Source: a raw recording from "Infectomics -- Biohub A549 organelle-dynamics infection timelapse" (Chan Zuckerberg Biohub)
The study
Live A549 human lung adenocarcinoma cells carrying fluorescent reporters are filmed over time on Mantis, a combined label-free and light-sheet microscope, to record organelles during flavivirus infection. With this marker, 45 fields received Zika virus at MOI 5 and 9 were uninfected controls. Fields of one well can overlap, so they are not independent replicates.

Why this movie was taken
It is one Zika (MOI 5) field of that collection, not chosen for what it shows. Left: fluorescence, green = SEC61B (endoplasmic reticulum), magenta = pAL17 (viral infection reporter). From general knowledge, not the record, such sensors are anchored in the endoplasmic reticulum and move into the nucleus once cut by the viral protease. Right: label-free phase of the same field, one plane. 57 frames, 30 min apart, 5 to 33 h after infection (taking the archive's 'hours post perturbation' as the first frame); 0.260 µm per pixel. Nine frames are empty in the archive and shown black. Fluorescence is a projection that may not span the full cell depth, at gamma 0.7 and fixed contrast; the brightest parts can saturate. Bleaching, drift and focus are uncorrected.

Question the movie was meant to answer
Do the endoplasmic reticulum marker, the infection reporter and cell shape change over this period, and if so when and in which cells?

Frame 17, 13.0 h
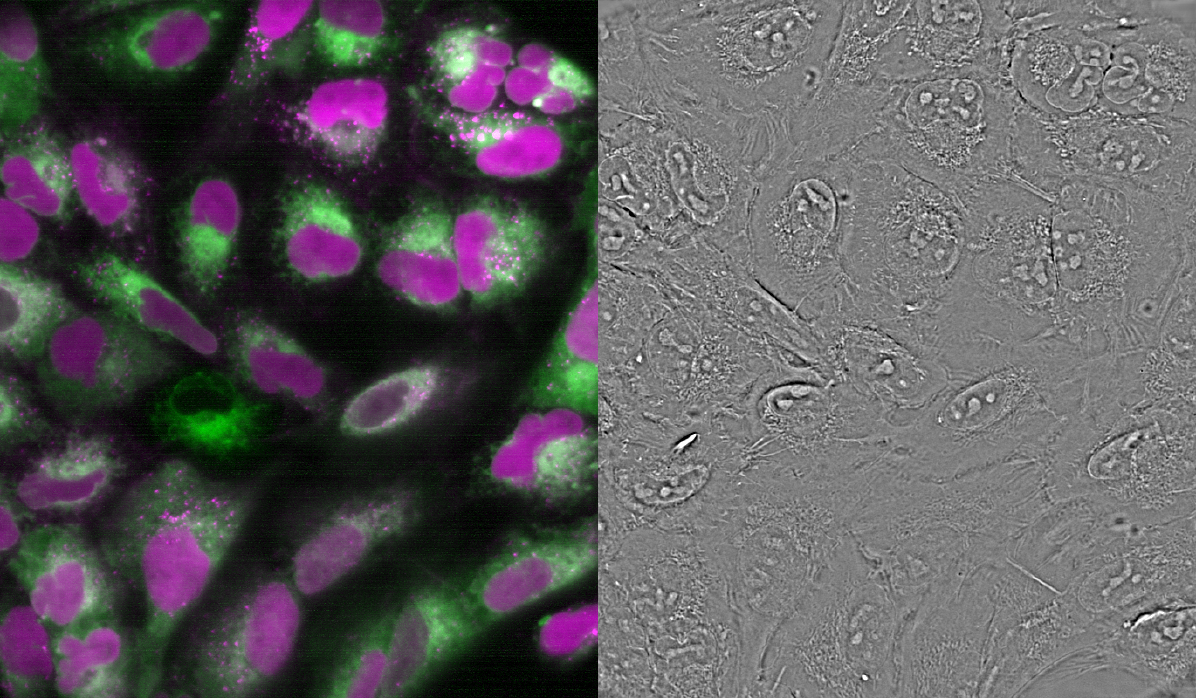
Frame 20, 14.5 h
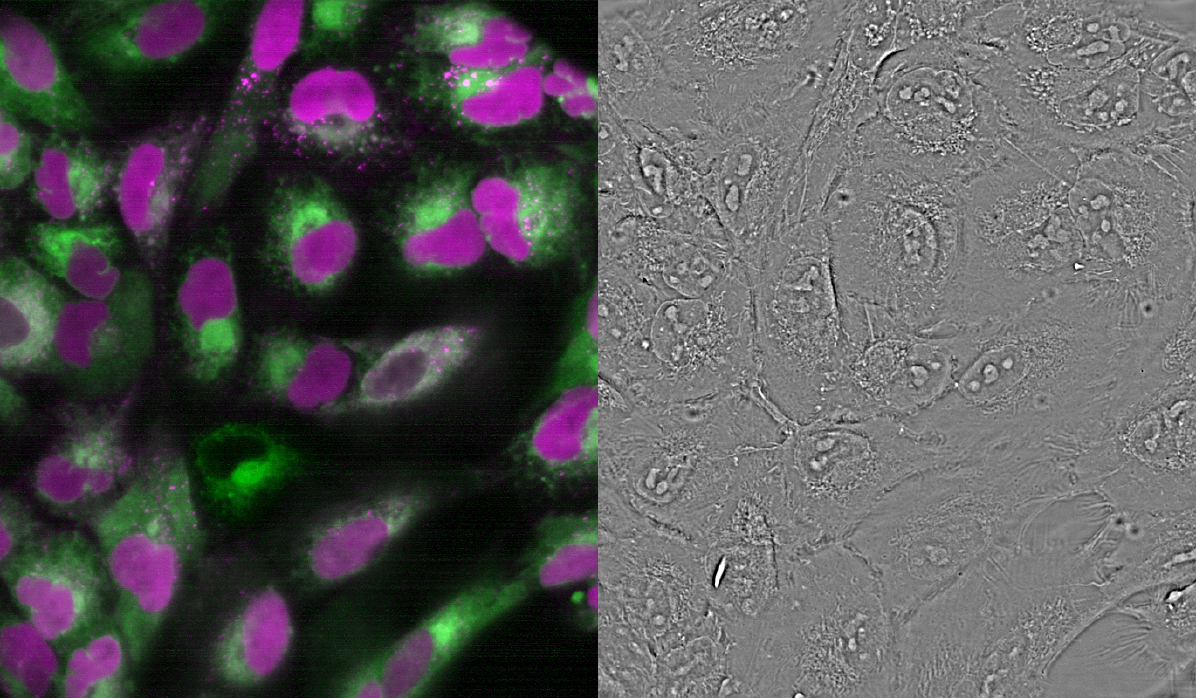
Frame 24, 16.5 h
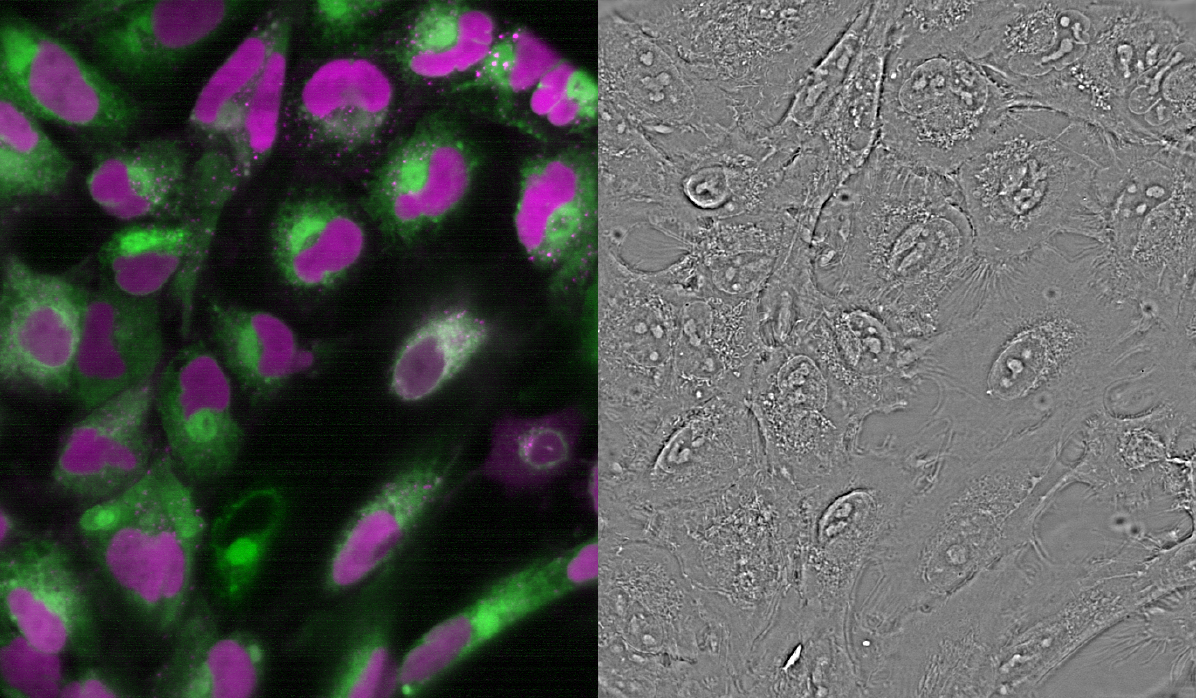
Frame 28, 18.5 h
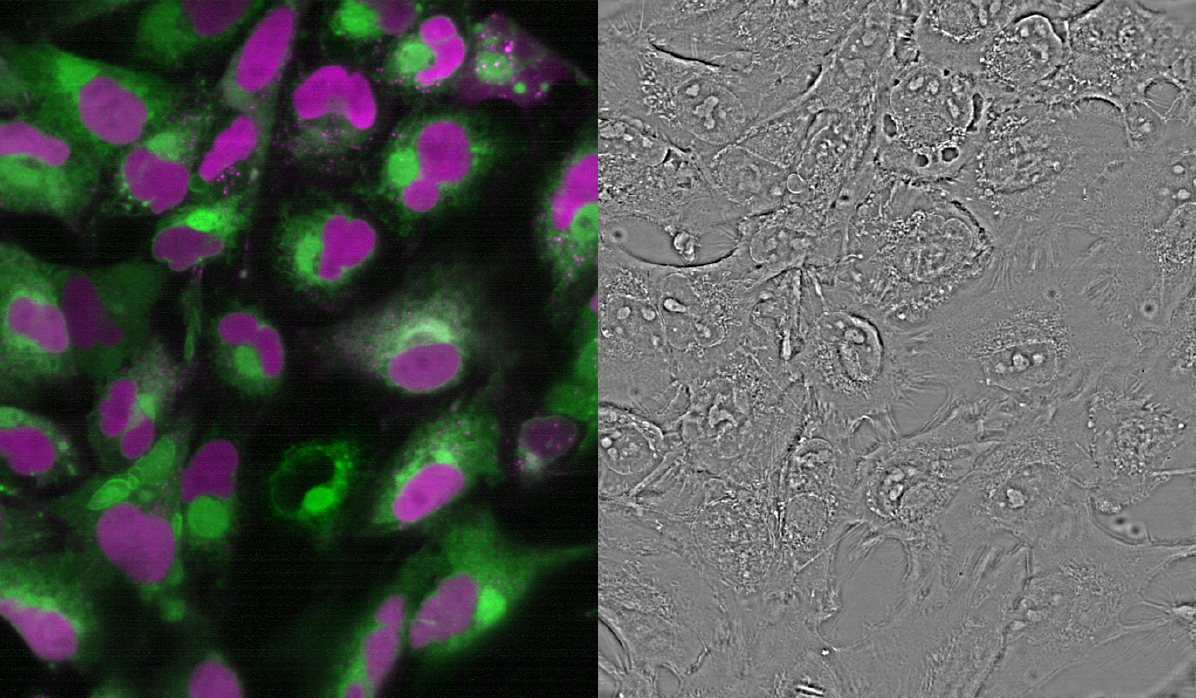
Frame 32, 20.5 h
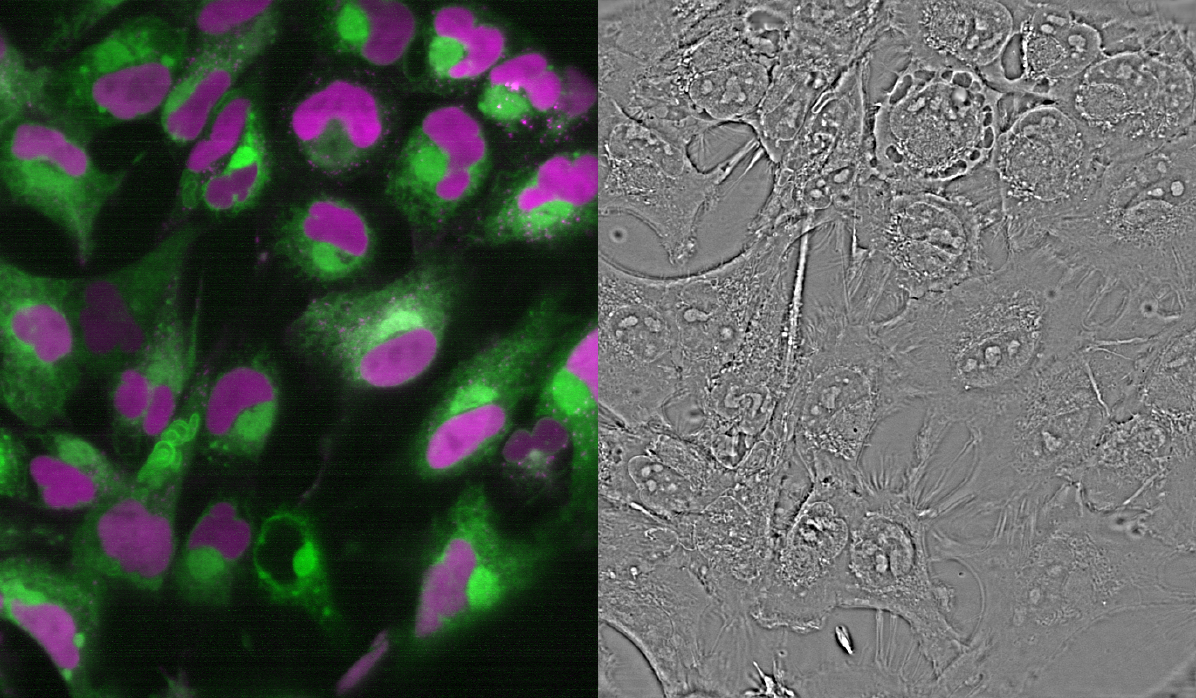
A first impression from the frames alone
Perinuclear ER body travels around the nucleus in the same rotational sense in four infected cells. The frames show the dense ER changing sides of the nucleus stepwise. In the ER-cap cell it lies above the nucleus at 13 h, to the left at 16-18.5 h, below at 20-26 h, lower right at 28 h and above again at 30.5-31 h, close to a full turn. In the kidney-nucleus cell it goes upper left, below (about 19 h), right (about 22 h), upper right (24 h). In the pale cell it goes upper right, above, left, below between 17 and 24 h. The two-lobed cell moves from above to lower left between 13 and 21 h and then stalls. All four turn counter-clockwise in the image. The pAL17-rich notched cell and the small cell left of the ER-cap cell keep their bodies on one side, and the right-hand touching cell seems to move about a quarter turn the other way, so rotation of the whole field is not the cause. Dynein- and microtubule-driven nuclear rotation and intrinsic cell chirality are known in other adherent cells. Inference: nucleus and replication membrane may rotate as one unit, or the centrosome-linked body may orbit the nucleus. The notes treat position changes only as migration.

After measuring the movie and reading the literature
Dense ER circles the nucleus, mostly one way
In one Zika-infected field, the dense patch of endoplasmic reticulum beside the nucleus travelled roughly half to three-quarters of the way around it in the same direction in four of five neighbouring cells; one uninfected cell made a similar half turn, so infection is not required, and whether the shared direction means anything is unproven.

The tests that would give cause (a centrosome marker, inhibitors, a compact ER marker in uninfected cells) cannot be run here, so what follows is motion, not mechanism.

When Zika virus compacts a cell's endoplasmic reticulum (ER) into a bright body beside the nucleus, one might expect the body to stay put. In four of four named cells it does not: it moves stepwise round the nucleus, counter-clockwise in the image. The ER-cap cell turned 242 degrees in 13.5 h, the kidney-nucleus cell about 270-280, the pale cell 211 and the two-lobed cell 153 before stalling. One of the four, the cap cell, later completed its turn, abruptly, as another cell arrived. The touching fifth cell turned the opposite way. The field itself did not rotate or drift. A projection could distort single steps, but not the passage through successive sides.

Is the shared sense meaningful? Four against one is within chance. Over the field 21 of 29 segments are counter-clockwise, with a weaker bias when the four are removed, and it vanishes late. None of three other infected fields shows a significant bias. All six field means lean the same way, and so do most large turns accepted by eye, but that selection is post hoc, segments are not independent and the image orientation is unrecorded. A weak handedness of A549 cells is possible, not established.

Is the virus needed? No: an uninfected cell carried its denser ER and nuclear indentation about 209 degrees in 7.5 h. That is one of 61 control segments, and control ER is diffuse, so equal average rates count for little. Against a simple account, turns of at least 100 degrees are commoner here (5 of 29) than in the other infected fields (1 of 49), and I cannot say why this field differs. An increase by infection is unlikely but not excluded.

Do nucleus and body turn together? In the one cell with a readable nucleolar axis, no: between frames 24 and 30 the body advanced about 50 degrees while the axis turned back about 35. In three others partial co-rotation is suggested, with poor correlation. Bodies also tend to face the direction of travel, yet the cap cell turned nearly in place.

The record has no paper. The nearest paper opened shows one-sense rotation of nucleus and cytoplasm in Caco-2 carcinoma cells. The Zika body is known to hold the centrosome and to form by inward convergence. What is left as new is small: hours-long circling of that body in four cells, with slip in one.

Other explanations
1. Chance agreement of sense among selected neighbours, about 50%. For: 4 to 1 is ordinary for a fair coin (two-sided p 0.375, arithmetic); no shared sense in 3 of 3 other infected fields; the late frames reverse. Against: field-wide Wilcoxon 0.002.
2. Weak intrinsic CCW bias of A549 cells, about 40%. For: 6 of 6 field means positive (p 0.03) and 105 segments outside this field give Wilcoxon 0.014. Large turns accepted by eye: controls 6 of 6 CCW, other infected 1 of 2, this field 7 of 9 counting the touching cell. Against: that eye selection is post hoc and unblinded; sign test outside this field 0.078 (62 of 105); controls are one well and may overlap.
3. Repositioning with migration direction, contributes, about 30%. For: body lies on the leading side (mean cosine 0.30 here, 0.43-0.47 controls). Against: the cap cell turned nearly in place.
4. Neighbour forces or collisions, about 20% for single steps: the last part of the cap cell's turn; constellation-ER correlation 0.38.
5. Rotation driven or increased by the virus, about 12%. For: three half turns or more besides the two-lobed cell occur in this infected field. Against: a control does the same, other infected fields do not.
6. Projection: a body rolling over or under the nucleus would look like a side change, and the projection may miss depth. It could distort single steps (about 10%) but not stepwise passage through left, below and right. Drift, camera rotation or segmentation error for the four cells: under 3%.

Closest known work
Nearest: PMC12387757 (opened, passages). Isolated Caco-2 carcinoma cells; nucleus and cytoplasm rotate always clockwise from above, about 50 deg/h, actomyosin-driven. Same: one-sense rotation in an epithelial cancer line. Differs: single, round, non-migrating, uninfected, no exceptions.
PMC8699624 (opened, passages): Zika ER gathers into one juxtanuclear viroplasm with the centrosome at its core; cites Procter 2018 (not opened) on a cytomegalovirus compartment controlling nuclear rotation. No circling in the passages read.
PMC10754076 (opened, passages): live Zika ER compartments move toward the nucleus and merge, independent of microtubules and actin. Radial convergence; no rotation in the passages read.
PMC9640912 (opened, passages): dengue protease reporter with live ER; perinuclear intensity only.
PMC6237597 (opened, passages): nuclear rotation in a Caco-2 sheet.
PMC10942803, PMC6527183 (not opened, abstracts): left-right organelle position as cell chirality.
Left as new: hours-long circling of a compacted ER body in four Zika-infected A549 cells, and slip past the nucleus in one.

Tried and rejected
Corrected on re-check: the cap cell's speed was given as 8-13 deg/h and is about 18; circling was claimed in 5 of 5 other movies and is 4 of 5 for quarter turns, 1 of 5 for half turns; control count is 61 segments (60 after filtering). A strict tracker missed the kidney and pale cells. Rejected or doubtful tracks: A2 fov7 -104 (gap between cells), A2 fov7 +83 (ends in a gap) and +94, A2 fov2 +89 (ambiguous); B4 +81 and this field +71 (neighbour ER), B2 +89 (ambiguous). The automatic validity filter kept the gap track, so control counts carry junk. Virus requirement rejected; whole-field rotation rejected; 'one unit' rejected for the pale cell only. Not testable here: centrosome, dynein, actin, true handedness.

